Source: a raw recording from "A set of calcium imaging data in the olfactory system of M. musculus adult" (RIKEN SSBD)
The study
The collection holds in vivo two-photon calcium recordings from sensory neurons, their axon terminals in glomeruli, and mitral/tufted cells of adult mice. It was made to compare activity during nasal airflow and during odors at several dilutions.

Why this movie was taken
It is one of many odor recordings, not chosen for what it shows. A living, tracheotomized mouse gets artificial sniffing (one cycle per 0.6 s, inferred) and methyl benzoate 1:100 (from the file name). GCaMP3 reports calcium in mitral/tufted cells, inferred to be dendrites in glomeruli. Both panels show the same 509 x 509 µm field. Left: fluorescence in gray. Right: dF/F against the mean of 48-53 s; black no change, red to yellow to white increases, blue to cyan decreases. There are 88 frames, 0.429 s apart, from 39.9 to 77.3 s of an 81 s recording. Odor onset at about 55 s is inferred from other trials, not recorded. Frames are a 3-frame running mean, too slow to resolve sniffs; flicker may be aliasing. Motion and bleaching are uncorrected.

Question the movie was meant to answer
Does the calcium signal in this field change around odor delivery, and if so where, when and in which direction?

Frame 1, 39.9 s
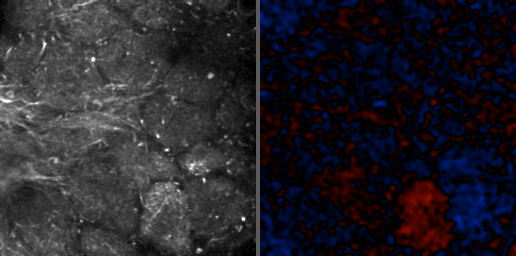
The field is the glomerular layer of a living mouse's olfactory bulb, where mitral and tufted cells push their apical dendrites into glomeruli and branch into tufts. Each glomerulus normally collects axons from sensory neurons expressing one odorant receptor, so its tuft reports that receptor's input after local inhibitory interneurons have reshaped it. GCaMP3 brightens when calcium enters these dendrites through synaptic receptors and voltage-gated channels. Dim rounded neuropil territories, probably individual glomeruli, are separated by darker borders and crossed by bright fibre bundles; one glomerulus shows an especially clear filamentous tuft.

Artificial sniffing keeps air moving through the nose, and airflow alone can drive some sensory neurons mechanically or through residual odor. The experiment will ask how methyl benzoate changes this ongoing activity.

No odor is expected yet, but the bulb is not uniformly quiet. Calcium in the tuft-rich glomerulus is above its later reference level across its whole outline, while the adjacent territory is modestly below its own. A weaker, patchier elevation lies in nearby neuropil, and elsewhere the signal is mostly noise. Such glomerulus-shaped differences suggest spontaneous or airflow-driven fluctuation, possibly aliased sniff coupling; slow drift in baseline remains possible.

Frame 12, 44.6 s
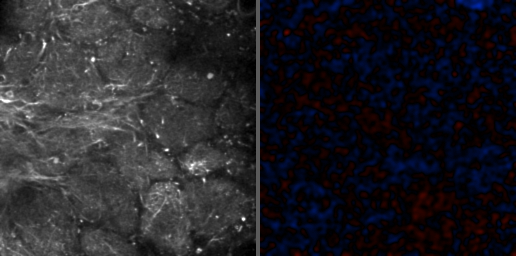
The mitral/tufted network keeps fluctuating without settling into a sustained response, as expected before odor. In the tuft-rich glomerulus, the large calcium elevation is gone within about a second. Weaker elevations then return near 41.6 and 42.9 s, with a faint one remaining now. This repeated rise and fall weakens my earlier suggestion of slow baseline drift there.

The round glomerulus where the fibre bundles end rises from about 40.8 s, brightens together with neuropil along the bundles around 41.6 s, and is near reference by 42.5 s; at about 6% it is the largest rise after the first frame. The territory beside the tuft-rich glomerulus loses most of its initial deficit, then tends to be slightly high when its neighbour is low. Activity therefore varies between glomeruli, perhaps because receptor-specific airflow input arrives at different sniff phases and local inhibition differs.

The roughly 1.5 s spacing is what a 0.6 s sniff would produce when sampled every 0.429 s, so sniff-locked calcium is plausible, though a few weak cycles cannot prove it. The first frame may look stronger partly because it averages fewer frames and so smooths a fast pulse less.

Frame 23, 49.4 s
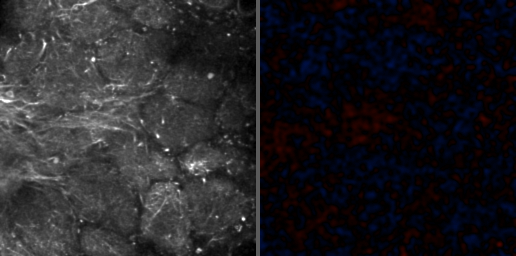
Before odor, the mitral/tufted network still produces brief activity confined to single glomeruli. The clearest example is the round glomerulus where the fibre bundles end: calcium begins to rise around 46.8 s, fills most of its outline by 47.6 s, and is back near reference by 48.5 s. The same glomerulus led the 41.6 s event, so it bursts repeatedly, here without the bundles or its neighbours joining in. This is probably a shared burst in that glomerulus's tufts, driven by its own receptor input or by local excitation among its dendrites. No comparable rise recurs there 1.5 s later, so sniff aliasing alone explains it less well.

The tuft-rich glomerulus keeps its weak alternation, peaking near 45.9 s at about 5% and slightly low at 46.8 s. A glomerulus at the field's edge stays about 7% below reference until about 47 s and reaches it only by 48.9 s, a slower change that could be tonic activity, local inhibition lifting, or drift.

The present quiet, with only faint elevation along the fibre bundles, is partly built in, because these frames now contribute to the reference.

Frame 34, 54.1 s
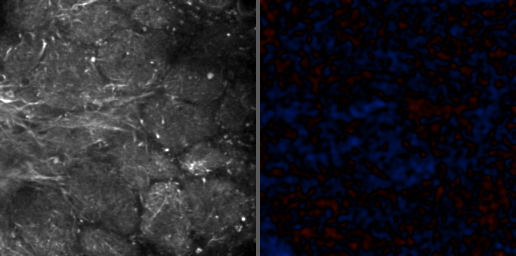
Before the inferred odor onset, the mitral/tufted network still shows only weak activity that moves from glomerulus to glomerulus. At 50.2 s calcium rises across a round glomerulus beside the fibre bundles and, separately, in the tuft-rich glomerulus. The first is back near reference by 51.1 s, while the tuft-rich one is faintly raised again at 51.9 s, roughly the spacing expected from aliased sniffing. The glomerulus where the bundles end is slightly raised at 51.9 and 52.4 s, with a patch along one border at 54.1 s.

The less transient change is a shallow fall along the fibre bundles and adjoining neuropil, clear by 53.2 s and still present at 54.1 s. These dendrites were slightly above reference at 49.4 s, so they may be losing weak ongoing drive or coming under local inhibition. A small focus shift could also dim these bright fibres. Because it begins before about 55 s, an onset that is itself inferred, I would not call it an odor response.

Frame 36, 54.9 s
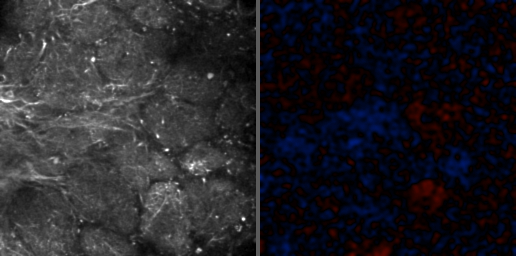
Calcium has just risen in the mitral/tufted dendrites of the tuft-rich glomerulus, at about the inferred odor onset. At 54.5 s only a scrap near its upper border was raised, but by 54.9 s the elevation fills its upper half and stops at the glomerular border, as expected if tufts sharing one receptor's input are driven together. A smaller patch appears in a glomerulus at the field's edge. This could be the first odor-driven input, since averaging may mix in a slightly later sample. However, the tuft-rich glomerulus has pulsed before, and 3 s after its 51.9 s rise fits two aliased sniff cycles, so only persistence would separate the two.

The glomerulus where the bundles end keeps its weak border elevation, now reaching further inward. Dendrites along the bundles remain below reference, as does the small glomerulus with bright puncta, which has been about 3–5% low since 53.7 s. Local inhibition could lower both, but reduced tonic drive or slight focus drift remain possible.

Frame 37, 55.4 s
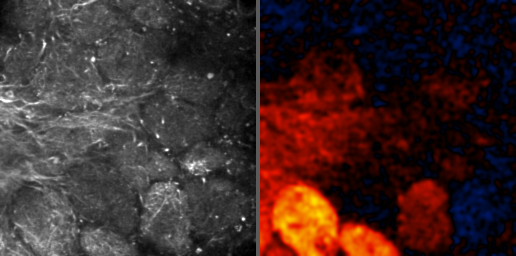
Mitral/tufted cells now respond strongly and selectively, almost certainly to methyl benzoate reaching the nose. Two neighbouring glomeruli at the field's edge go from reference to the strongest calcium seen so far within one frame. The larger was dim, but its branching tufts now stand out in the raw fluorescence. The signal fills each glomerulus and stops sharply at its border, while the glomerulus beside them stays near reference. Receptor-specific sensory input exciting all the tufts of a glomerulus together would produce this; motion would not. Averaging may blur the onset and understate the jump.

The tuft-rich glomerulus is now raised throughout, more weakly, so its 54.9 s rise may have been the start of the response. Dendrites along the fibre bundles swing from below to above reference, as do neuropil beyond them and, faintly, the small glomerulus with bright puncta, through weaker input or perhaps out-of-focus light from active processes. The territory beside the tuft-rich glomerulus dips by about 4%. Lateral inhibition is possible, but these two neighbours tended to move in opposition before odor, so a trough of airflow-driven activity could look the same.

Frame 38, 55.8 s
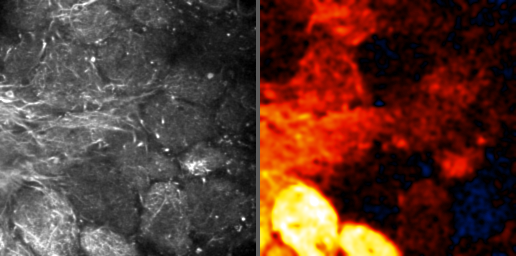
The odor response is recruiting more glomeruli. In the two edge glomeruli, mitral/tufted calcium climbs toward the top of the display range, and their tufts brighten further in raw fluorescence; averaging spreads one abrupt rise over three frames, so this growth need not mean that their drive is still increasing. Dendrites along the fibre bundles rise too, as does the adjoining glomerulus, whose sharp border against an unresponsive neighbour argues for its own activity rather than scattered light alone. The small glomerulus with bright puncta, barely raised at 55.4 s, now brightens clearly. Another glomerulus at the far edge joins only now, perhaps because its receptor binds methyl benzoate more weakly and needs longer to drive the cells.

The tuft-rich glomerulus instead falls back toward reference, so its 54.9 s rise now looks less like the start of a sustained response; it may be another pulse, or brief excitation cut short by inhibition. The territory beside it remains below reference, so its dip is unlikely to be only noise; lateral inhibition or a trough of airflow-driven activity remains possible.

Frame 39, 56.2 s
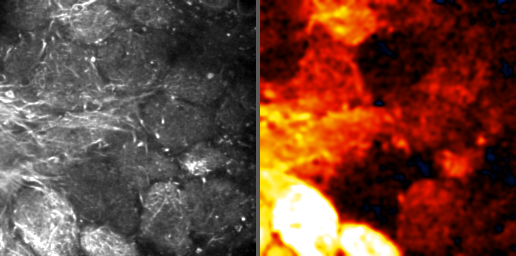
About a second after it began, the odor response is reaching full strength, mostly within dendrites already recruited. Mitral/tufted calcium in the two strongest edge glomeruli now saturates the dF/F display, so their further growth can't be read there. The fibre bundles and the small glomerulus with bright puncta climb again, completing the three-frame ramp that averaging makes of one abrupt onset, so nothing here requires input to accumulate over sniffs. The far-edge glomerulus doubles its elevation while running about one frame behind, a delay near 0.4 s that would fit a weaker or later receptor input. Two glomeruli bordering these active areas remain near reference, which supports receptor selectivity over a general rise or spreading scattered light.

The tuft-rich glomerulus rises again across its outline, most in its upper half, so excitation simply cut short by inhibition no longer fits. Its dip at 55.8 s may be aliased sniff coupling on top of a weak odor response. The territory beside it returns from below reference at the same time. That parallel recovery weakens my case for lateral inhibition: any suppression was brief, and a shared sniff-linked fluctuation or scattered light could explain both.

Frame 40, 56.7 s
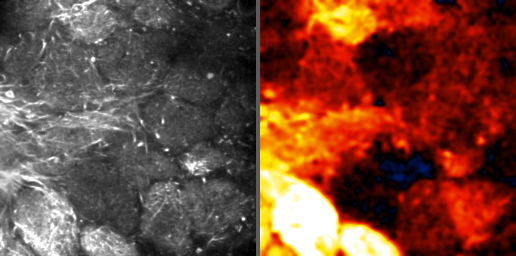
Odor-driven activity is now being reshuffled among the weaker glomeruli, while the strongly driven ones hold. Mitral/tufted calcium rises across the territory beside the tuft-rich glomerulus, which was below reference when the response began, while the tuft-rich glomerulus itself falls back slightly. Because these neighbours now move in opposite directions, the shared fluctuation or scattered light I suggested at 56.2 s no longer explains them well. They may be driven at different phases of the sniff, which slow sampling would turn into alternation, as they seemed to be before odor; late recruitment or rebound from brief inhibition is also possible.

Just above the tuft-rich glomerulus, scattered dips have merged into a continuous patch below reference, bounded by active neighbours. Inhibitory interneurons recruited by the strong glomeruli could be suppressing ongoing calcium there, but the dip is shallow and needs to persist.

The two strongest glomeruli stay saturated, and the fibre bundles and small glomerulus with bright puncta plateau. The far-edge glomerulus instead climbs by about half again, to roughly 75%, and a round neighbour along that edge about doubles its elevation, so recruitment is still spreading there.

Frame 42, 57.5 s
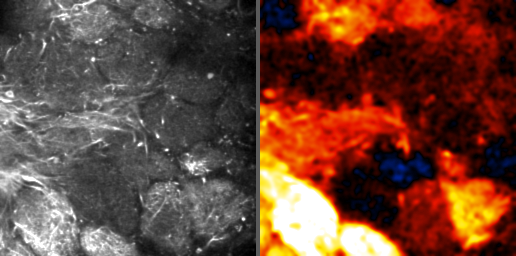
The odor response is sorting into late-building, sustained and transient glomeruli. Mitral/tufted calcium in the territory beside the tuft-rich glomerulus climbs steadily to about 60%, filling it to its border while its tufts brighten in raw fluorescence. The tuft-rich glomerulus stays only weakly raised, so alternating sniff phases alone cannot produce this climb. Delayed recruitment fits better: input may accumulate over sniffs, or early inhibition may be lifting.

The far-edge glomerulus is already past its peak, down from about 75% at 56.7 s to near 50%, while its round neighbour crests. The glomerulus adjoining the fibre bundles has meanwhile lost most of its elevation, mainly by 57.1 s. The bundles decline only modestly, supporting activity of its own rather than light scattered from them. Weak neuropil elevation elsewhere also recedes, perhaps through adaptation or inhibition.

The dip above the tuft-rich glomerulus persists, and others deepen at a far corner and beside the small glomerulus with bright puncta. Suppression of ongoing activity is therefore more plausible, though focus drift remains possible. The two strongest glomeruli remain saturated.

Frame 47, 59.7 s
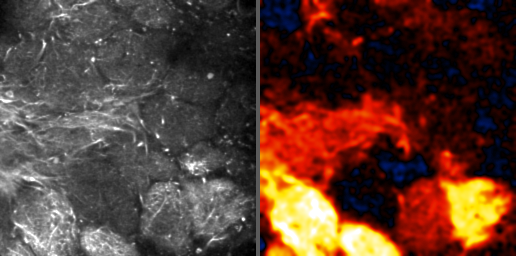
The odor response is narrowing as some glomeruli shut off while others stay active. Mitral/tufted calcium in the far-edge glomerulus falls steeply between 57.5 and 58.4 s and is near reference by 59.7 s; its neighbour along that edge fades too. Thin processes crossing the far-edge glomerulus remain raised, so they may belong to cells driven through other glomeruli.

The two strongest glomeruli decline more slowly, dropping out of saturation in patches from about 58 s. The late-building glomerulus instead keeps climbing, with most of its rise done by 58.8 s. These opposite courses argue against odor simply ending, and against bleaching or uniform focus drift. Receptor adaptation and inhibition of sensory terminals or tufts, differing between glomeruli, probably contribute.

Shallow dips persist above the tuft-rich glomerulus and become more continuous in the unresponsive glomerulus beside the strongest pair, which favours sustained local suppression. The tuft-rich glomerulus stays weakly and steadily raised, and the fibre bundles weaken only slightly.

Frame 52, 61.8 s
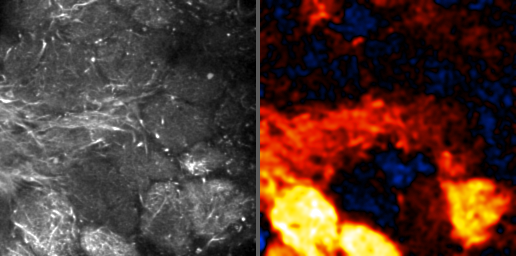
Excitation is fading in the mitral/tufted cells while the suppressed areas grow. Calcium in the two strongest glomeruli slips by about a tenth, with little saturation left. The late-building glomerulus has passed its peak and loses about a quarter of its elevation in two seconds, the larger proportional decline. Signals this prolonged outlast GCaMP3's decay, so odor, or residue in the nose, probably still drives these cells.

The dip above the tuft-rich glomerulus deepens, and the unresponsive glomerulus beside the strongest pair falls below reference more evenly. The far-edge glomerulus, near reference at 59.7 s, drops below it from 60.5 s. Lasting inhibition or loss of tonic input after adaptation could explain that undershoot; the fainter, scattered dips nearby may partly be bleaching or focus drift.

The tuft-rich glomerulus does not stay steady as I said: it weakens by 60.5 s, partly recovers at 61.0 s and is down to about 8% by 61.8 s, still within a declining response. The spacing fits aliased sniffing on top of that decline. The glomerulus where the bundles end rises faintly from 61.4 s, too little yet to interpret.

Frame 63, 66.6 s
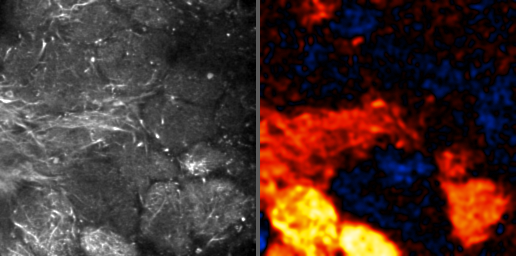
Mitral/tufted cells are losing their odor drive at rates that differ between glomeruli. The late-building glomerulus loses about a third of its elevation, slowly at first and faster from about 64 s, until its whole tuft is only moderately raised. The larger of the two strongest glomeruli fades by nearly as large a fraction, more steadily, while the smaller one, the fibre bundles and the small glomerulus with bright puncta barely weaken. Late recruitment followed by faster loss would fit a less sensitive receptor as odor or its residue clears, but fading in a strongly driven glomerulus as well favours adaptation or inhibition; in other work, glomerular habituation came largely from the sensory neurons (PMC4585128). Odor offset is unknown.

The tuft-rich glomerulus still pulses, raised at 62.7 and 64.0 s and faintly at 65.7 s, before nearing reference. Following its 61.0 s rise, this spacing strengthens the case for aliased sniff coupling. The late-building glomerulus now ticks upward in the same frames, whereas before odor the two alternated, so odor may have shifted the sniff phase at which its cells are driven. The faint rise where the bundles end peaks near 62.5 s and is gone by 66.6 s, so it was a brief activation.

The dip above the tuft-rich glomerulus persists without clearly deepening, so suppression has levelled off rather than continuing to grow. Inhibition outlasting peak excitation is plausible, but so is baseline drift.

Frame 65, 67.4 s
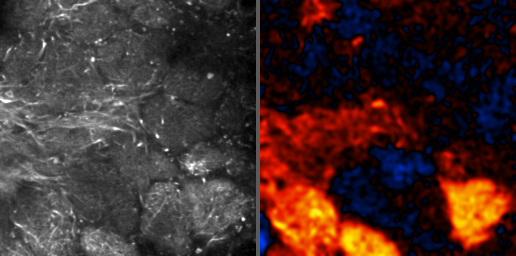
The mitral/tufted response changes abruptly, and glomeruli move in opposite directions. After almost no change by 67.0 s, calcium in the two strongest glomeruli drops by 67.4 s more than it had slipped over the preceding seconds, and the fibre bundles and small glomerulus with bright puncta fall with them. So synchronous a loss suggests that odor is ending or sensory input has dropped, although the offset time is unknown and averaging blurs it.

The late-building glomerulus instead reverses its decline, rising slightly at 67.0 s and clearly by 67.4 s across its whole outline, with brighter tufts in raw fluorescence. Focus drift or bleaching would not easily do this. Inhibition from more strongly driven circuits may be lifting, or its cells may rebound at odor offset. This weakens my view at 66.6 s that its faster decline reflected a less sensitive receptor losing odor.

The dips above the tuft-rich glomerulus and in the unresponsive glomerulus broaden slightly, perhaps partly because less light scatters from their neighbours.

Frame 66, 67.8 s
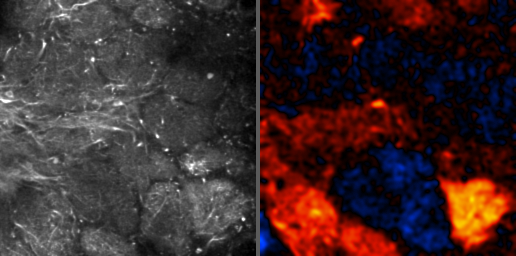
The odor-driven glomeruli keep losing calcium while others become active, so the network is reorganizing rather than simply shutting off. Mitral/tufted tufts in the two strongest glomeruli fall again, most in the smaller one, and the fibre bundles weaken with them. This continued synchronous fall supports a loss of sensory input, as at odor offset, with averaging and GCaMP3 decay drawing it out. The late-building glomerulus simply holds its renewed elevation.

At the far edge, the suppressed glomerulus recovers to near reference and a round neighbour rises across much of its area. Release from inhibition or an offset rebound could explain both, though one frame cannot exclude a brief pulse.

The tuft-rich glomerulus now drops below reference across much of its outline, joining the dips above it and in the unresponsive glomerulus. Its active neighbour stays bright, so lost scattered light is a poor explanation there. Local inhibition is plausible, but this glomerulus pulses, so the drop must persist to count as suppression.

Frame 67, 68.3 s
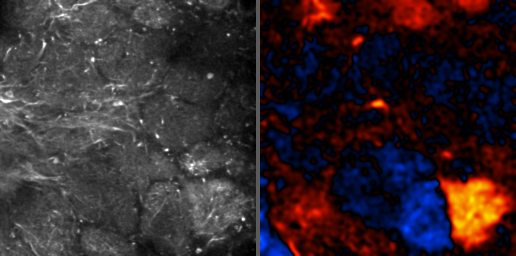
The mitral/tufted cells excited most strongly by odor are now losing most of that excitation. Calcium in the smaller of the two strongest glomeruli falls almost to reference and in the larger to a weak elevation, while the fibre bundles and small glomerulus with bright puncta return to near reference. A third consecutive drop is what one abrupt loss of input would produce after averaging and GCaMP3 decay, so odor offset now looks likely. One compact process beside the bundles does not fall at all: it has been brightening slowly since about 57 s and now stands near 45% above reference. Either a cell responds slowly there, or a slow tissue shift is bringing the process into focus.

The late-building glomerulus holds its elevation, while the tuft-rich glomerulus beside it sinks further below reference, right up to their shared border. This second, deeper frame favours suppression over a pulse trough, perhaps by inhibitory interneurons that the active neighbour recruits, although withdrawn tonic input could also contribute.

At the far edge, the round glomerulus stays raised with a clearer outline and another beside it brightens, which makes offset-linked excitation or release from inhibition more plausible there.

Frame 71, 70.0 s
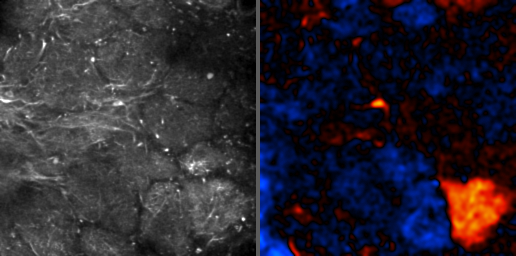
The odor response has mostly collapsed, leaving one glomerulus active above a field slightly below its pre-odor level. Calcium in the larger of the two strongest glomeruli falls mostly by 69.1 s to a single hotspot, probably a process whose cell is still active. The late-building glomerulus has lost only about a quarter of its elevation since 68.3 s, so its tufts are probably still being excited, since GCaMP3 decay alone would have dimmed them more, as it did in the strongest pair.

The round far-edge glomerulus loses its elevation around 69.1 s and is clearly below reference by 70.0 s, as is a neighbour; another stays weakly raised. Its excitation was therefore a brief offset-linked burst or pulse, followed by inhibition or reduced tonic drive, not a lasting release.

The tuft-rich glomerulus stays suppressed but begins to recover by 70.0 s, while its neighbour remains active, so that neighbour's activity alone cannot set its suppression. The mild, widespread deficit may include bleaching or focus drift, and a small axial shift could also explain the compact process, which has levelled off near 50% above reference.

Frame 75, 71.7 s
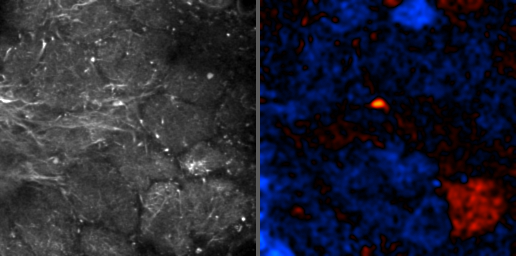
The last strongly active glomerulus is now losing its excitation. Calcium in the late-building glomerulus falls in every frame and across its whole outline, to less than a third of its 70.0 s elevation, while its tufts dim in raw fluorescence. A loss shared by all its tufts suggests that a common drive is fading, whether delayed input, local dendritic excitation or rebound. The fall is slower than the collapse of the strongest pair after the probable offset, so GCaMP3 decay alone does not set its pace and some drive may persist.

The tuft-rich glomerulus stays suppressed until about 71.3 s, so the recovery I saw starting at 70.0 s had stalled; only by 71.7 s does it move nearer reference. Inhibition weakening as its neighbour quiets would fit, but so would another pulse. The round far-edge glomerulus instead sinks further, so suppression there follows its own course, which bleaching or drift shared by the field would not explain. The compact process stays bright as weak elevation around it recedes, consistent with a single active cell or a small local shift in focus.

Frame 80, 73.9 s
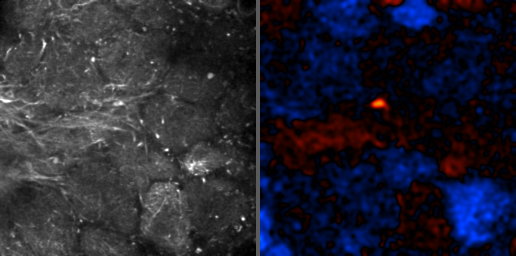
The late-building glomerulus loses its excitation and passes straight into suppression, reversing its balance with the tuft-rich glomerulus next to it. Its calcium crosses reference between 72.1 and 72.6 s and deepens across its whole outline to about 17% below, while its tufts fade in raw fluorescence. GCaMP3 decay can end at baseline but not undershoot it, so these cells have probably lost tonic, airflow-driven input or come under inhibition. In other work, suppressed mitral/tufted calcium nearly always came with reduced glutamate input (PMC8059884), which favours lost drive. Any drive I thought might persist at 71.7 s was gone within about a second.

The tuft-rich glomerulus leaves suppression as this happens and is weakly raised from 73.0 s. That order fits release from its neighbour's inhibition, though it could be another pulse, and the dip above it persists regardless.

Dendrites along the fibre bundles slowly regain weak calcium, as does the small glomerulus with bright puncta, perhaps as post-odor inhibition lifts. These opposite, glomerulus-bounded changes are hard to blame on bleaching. The round far-edge glomerulus stays suppressed.

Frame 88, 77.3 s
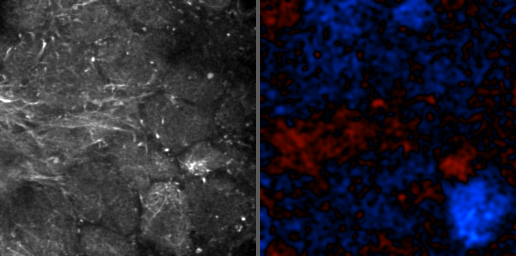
The mitral/tufted network is moving back toward baseline without fully reaching it by the last frame, some 10 s after the probable odor offset. The late-building glomerulus stays strongly below reference throughout and right up to its border, so its cells probably still lack tonic drive or remain inhibited; its unresponsive surroundings dim far less, so bleaching cannot account for this.

The tuft-rich glomerulus peaks at 74.7 and again at 76.0 s, then is near reference by 77.3 s while its neighbour remains suppressed. Simple release from that neighbour's inhibition, which I favoured at 73.9 s, therefore explains it poorly, and resumed sniff-linked pulsing fits better. The dip above it has become shallower, and the round far-edge glomerulus has partly recovered, as if suppression were wearing off locally.

Dendrites along the fibre bundles fluctuate, strongest at 76.9 s, and the small glomerulus with bright puncta rises slightly, so weak ongoing drive has probably returned there. The compact process fades gradually, consistent with one cell's activity subsiding, though a slow focus shift reversing could mimic it.

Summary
Each glomerulus normally receives axons from sensory neurons expressing one odorant receptor. These axons excite the mitral/tufted tufts there, while local interneurons inhibit them. Before odor, the tufts showed only weak, brief activity that differed between glomeruli. From 55.4 s, two neighbouring edge glomeruli were strongly excited up to their borders, dendrites along the fibre bundles more weakly. Further glomeruli joined over the next second or two; the far-edge one peaked at 56.7 s, and the one beside the tuft-rich glomerulus built more slowly to a peak at about 59–60 s. By then the far-edge glomerulus had returned to reference, while shallow suppression spread elsewhere. The larger edge glomerulus and the late-building one faded during the response. From 67.4 s the strongest glomeruli lost calcium together, probably at odor offset, and were largely back by 69.1 s. The late-building glomerulus instead brightened, faded from about 70 s and fell below reference by 72.6 s. The tuft-rich glomerulus was suppressed from 67.8 s, easing after 71.3 s. At 77.3 s the late-building glomerulus remained about 19% below reference, while others had nearly recovered.

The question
Calcium does change around odor delivery, and its location and direction are clear; the answer is partial because odor timing and cause are inferred. Increases appear at 55.4 s in the two edge glomeruli and along the bundles, and by 56.7 s in the late-building glomerulus. Decreases are shallower: at 59.7 s above the tuft-rich glomerulus and, near noise, in the unresponsive one, at 67.8 s in the tuft-rich glomerulus itself, and at 77.3 s in the late-building one. Glomerulus-shaped, opposing changes argue against motion or bleaching, though the faint widespread dimming could be either. Two other trials of this odor repeat the onset at 55.4 s and the collapse near 67–68 s, so both are locked to the trial schedule. Without a blank or recorded valve times, methyl benzoate remains a strong inference rather than a proven cause.

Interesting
1. The late-building glomerulus rises late, brightens again as others fall, then undershoots, and does so in all three trials. Its small dip at onset is clear only here and may be a trough of airflow-driven activity, so early inhibition is doubtful. Delayed input followed by loss of tonic drive could explain the rest; suppressed mitral/tufted calcium usually accompanies reduced glutamate input (PMC8059884). I am confident of the sequence but unsure of its cause. Imaging sensory terminals or glutamate, with and without GABA receptor blockade, would test it.

2. The tuft-rich glomerulus, weakly excited during odor, drops to about 14% below reference once the strongest glomeruli fall. In the other two trials it dips only about 5% for roughly a second. I am confident it happened here, but its depth varies and its neighbour's activity does not predict its recovery. Interneuron inhibition or reduced sensory drive is possible; varying odor duration and silencing periglomerular or short-axon cells would help.

3. The tuft-rich glomerulus pulses about every 1.5 s before, during and after odor, just as a 0.6 s sniff would alias. Before odor its late-building neighbour pulses half a cycle out of step; during odor the two pulse together. Both relations recur in all three trials, so odor probably shifts the sniff phase of the neighbour's drive. Averaging passes only about a fifth of this rhythm, so the 2% seen in the tuft-rich glomerulus may be near 11%. My confidence in airflow coupling is fairly high, in the phase shift moderate, because the sniff was not recorded. Imaging unaveraged at 20 Hz or faster while changing or stopping airflow would decide.

